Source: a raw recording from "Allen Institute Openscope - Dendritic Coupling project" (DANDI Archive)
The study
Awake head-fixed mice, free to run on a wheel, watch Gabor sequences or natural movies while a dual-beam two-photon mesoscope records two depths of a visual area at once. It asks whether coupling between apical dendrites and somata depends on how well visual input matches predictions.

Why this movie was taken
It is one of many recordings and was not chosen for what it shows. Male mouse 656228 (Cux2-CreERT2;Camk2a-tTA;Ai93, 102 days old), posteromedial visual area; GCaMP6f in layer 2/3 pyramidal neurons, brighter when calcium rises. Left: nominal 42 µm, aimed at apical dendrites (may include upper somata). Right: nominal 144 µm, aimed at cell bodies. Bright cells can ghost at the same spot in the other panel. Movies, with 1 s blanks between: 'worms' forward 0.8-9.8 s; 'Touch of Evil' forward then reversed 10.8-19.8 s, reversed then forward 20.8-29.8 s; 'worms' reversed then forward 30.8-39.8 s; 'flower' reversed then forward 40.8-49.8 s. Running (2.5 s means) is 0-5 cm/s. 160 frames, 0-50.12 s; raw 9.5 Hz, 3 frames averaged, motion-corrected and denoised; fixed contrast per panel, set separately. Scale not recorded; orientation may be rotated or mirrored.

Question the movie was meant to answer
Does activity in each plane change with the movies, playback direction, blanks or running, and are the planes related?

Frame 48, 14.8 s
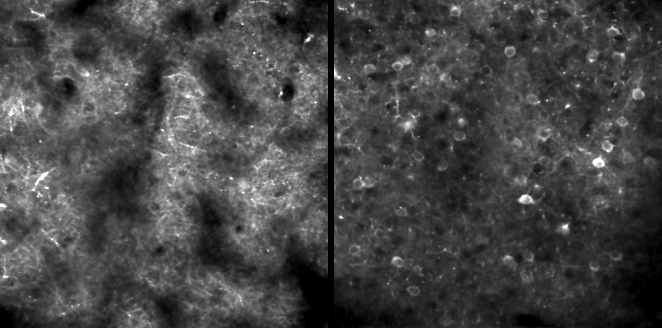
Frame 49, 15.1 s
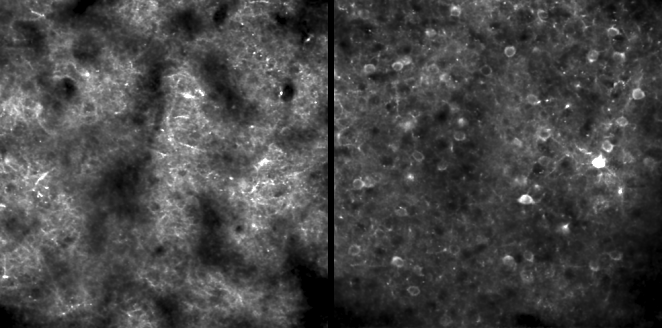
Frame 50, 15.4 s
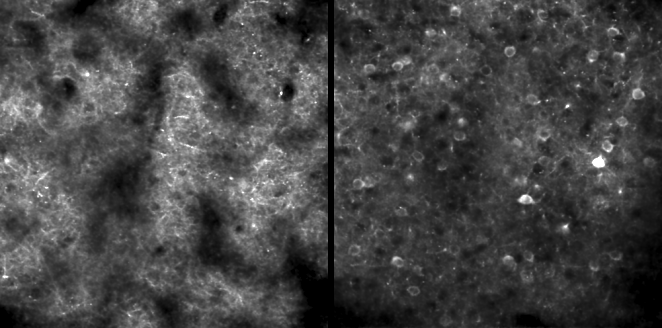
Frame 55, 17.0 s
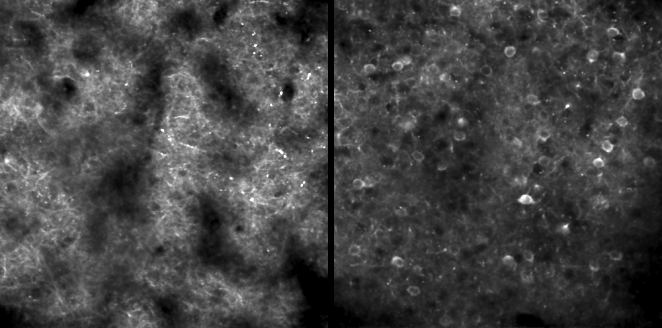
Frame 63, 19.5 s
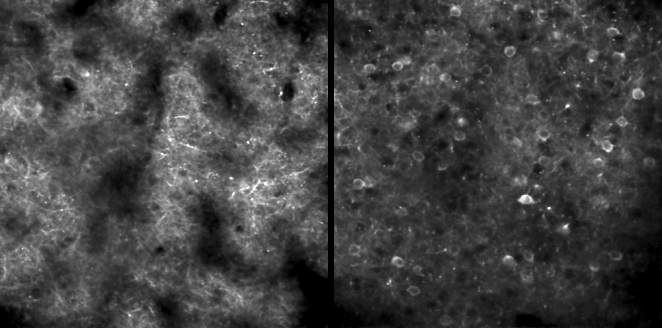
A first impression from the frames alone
Laterally displaced shallow segments follow one soma through strong bursts but not a weak event. Seen: the same offset segments rise and fall with this soma's proximal branches in both strong bursts, peaking at 15.1 and 35.3 s. They stay flat during its small event at 46.3-46.7 s. Ghosts appear at the same spot in the other panel, so the offset excludes simple ghosting. Inference: these are branches of this cell's own tuft, reached only by intense firing or by a regenerative dendritic event that accompanies it. Spike-rate-gated dendritic calcium is described for layer 5 neurons [PMC6974354]; finding it in an awake layer 2/3 cell would be useful. Three events in one cell also allow a simple detection-threshold account.

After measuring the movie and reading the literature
Dendrite signals do not simply scale with cell-body signals
In one mouse nerve cell filmed twice, three days apart, small stretches of dendrite near the brain surface lit up together in four of five strong cell-body bursts but showed no new signal in three smaller cell-body events, two of which were large enough that a simple scaled copy should have been visible.

A layer 2/3 pyramidal cell at 144 µm bursts twice in the main movie. At both peaks four shallow segments and a small fifth spot light up 38-103 pixels away. Three or more of the four main segments are on together in only five of 160 frames, all within these bursts. The deep panel is nearly flat at their positions, so they are not ghosts. Deep branches leave the soma toward them. I infer that they are its apical branches; no trunk could be traced.

The reader's argument rested on a weak event at 46.3-46.7 s. It is real in the soma, at 7% of burst size, and absent in the shallow segments. But it is also absent in the cell's own deep dendrites, and a proportional signal would have been only just detectable. That event alone says little. In the second burst, sustained firing kept soma and deep dendrites above the first burst's decay while the shallow set as a whole hardly responded, although single segments were mixed.

The same cell was found three days later. Over both movies the set lights in four of five bursts. At frame 95 a somatic rise of 112 counts came with strong signals in deep dendrites and all segments. Further somatic rises of 41 and 34 counts at frames 98 and 101 added nothing: deep dendrites changed by -10 and +3, where proportion predicts about +26 and +21. At frame 32 the soma was 2.4 times brighter than at 95, yet only B responded strongly and A not at all. A detection threshold does not fit these.

What is seen is the mismatch; the cause is untested. Known backpropagation that depends on spike timing and branch state fits best. Slow somatic calcium and a supralinear indicator could enlarge the late somatic rises, and averaging of three raw frames hides spike timing. Neither explains frame 32. A different owner for some segments does remain possible: a bright spot at (76,177) rises in all five bursts, segment A is late in one burst, segment D is poorly matched on the second day, and A, B and D each rise once without the soma. The third same-field clip had no burst and poor alignment, so it tests nothing.

The nearest opened paper, on layer 5 cells in awake V1, reports loss of smaller somatic events toward the tuft (PMC6974354); branch-specific and late-spike failures are reviewed (PMC13050696). Waters et al. 2003 on layer 2/3 tufts was not available. No paper on this dataset was found. This is a one-cell lead for a full-session plot with spike inference and a z-stack.

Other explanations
1. Proportional signal below noise: remains possible for the main movie's weak event (predicted 0.068, null sd 0.025; deep dendrites flat too). It does not fit frames 98, 101 and 32 of rec_15985018. About 12% as the whole account.
2. Segments of another cell co-active in network events: about 25%, about 35% for A and D. FOR: a bright spot at (76,177) also peaks at 49 and 113 and rises at frames 1, 32 and 95 of rec_15985018, that is in 5 of 5 bursts; frames 49 and 95 are population events; A is late in main burst 2 (26 at frame 112); single segments sometimes rise alone (A frame 80, D frame 73 in main; B frame 58 in rec_15985018). AGAINST: the spot's decay differs in burst 1 (0.76 of peak one frame later, the set 0.32), it is over 130 px from A, and in burst 2 its decay resembles the set's (0.44 against 0.41), which is neutral to favourable for this rival. It cannot explain deep dendrites joined to the soma going dark at 98 and 101.
3. Crosstalk ghost: excluded for A-D by position and by the flat deep panel; the soma's own ghost is at (264,162) in the shallow panel.
4. Tuft-initiated event leading the soma: about 20%. At frame 94 of rec_15985018 the set is at 0.55 of frame 95, deep dendrites 0.34, soma 0.17; one event of five, one 0.32 s frame, and slow somatic rise could do it.
5. Different calcium kinetics or indicator supralinearity: contributes to somatic tails and late rises; about 20% as the main reason for frames 98 and 101.
6. Processing: each frame averages three raw frames, so burst frequency and timing under 0.32 s are lost; clipping hides soma peaks (unclipped pixels, 142 of 182, were used); the authors' denoising could suppress brief faint dendritic signals, but frames 97-102 are about 2 s long. Motion: shifts read zero at the five frames checked, a weak test.

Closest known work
NEAREST OPENED: PMC6974354 (passages): awake mouse V1 layer 5, near-simultaneous soma and tuft imaging; at least 40% of somatic events attenuate toward the tuft, mostly small ones, attributed to low-frequency backpropagating spikes; slower kinetics in soma than dendrites. Same: strong events reach the tuft, smaller ones may not. Left as new: a layer 2/3 cell in PM, and events in which somatic size does not predict dendritic response.
PMC6821494 (passages): layer 2/3 motor cortex with somata; dendritic events mostly global, isolated ones rare; amplitude modulation within global events not excluded. It counts dendrite-without-soma events; here the reverse is the point.
PMC6664352 (passages): review; in anesthetized layer 2/3 cells backpropagation calcium falls with distance, negligible beyond 200-250 µm.
PMC13050696 (passages): review naming frequency-dependent, branch-specific and late-spike backpropagation failures, the mechanism invoked here.
PMC3693071 (passages): critical frequency for dendritic electrogenesis in rat PFC layer 2/3 and 5; such bursts occur in awake rats.
Waters et al. 2003 (PMC6740370, not available): by title, supralinear calcium influx into layer 2/3 tufts in vitro and in vivo; possibly the closest precedent, NOT READ. Two searches for further precedents could not be run, so novelty is not established.

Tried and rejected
Correlation maps against the ghost trace: too noisy beyond A-C. Deconvolution by per-region decay: negative late values, so event-to-event differences were used. Ghost as unsaturated soma readout: itself about a third clipped. Window-percentile traces in the same-mouse movies: contaminated by a crossing dendrite, apparently of a cell at (229,221), seen at frames 28-29 of rec_15985018; replaced by registered masks. rec_15984922: segment A's box rises at frames 79 and 144-152 without the soma; crossing dendrite or misalignment, unresolved and counted against a clean repeat. Automated soma-segment screen of six movies: not specific. Searches: a check added nothing new; checks were refused.

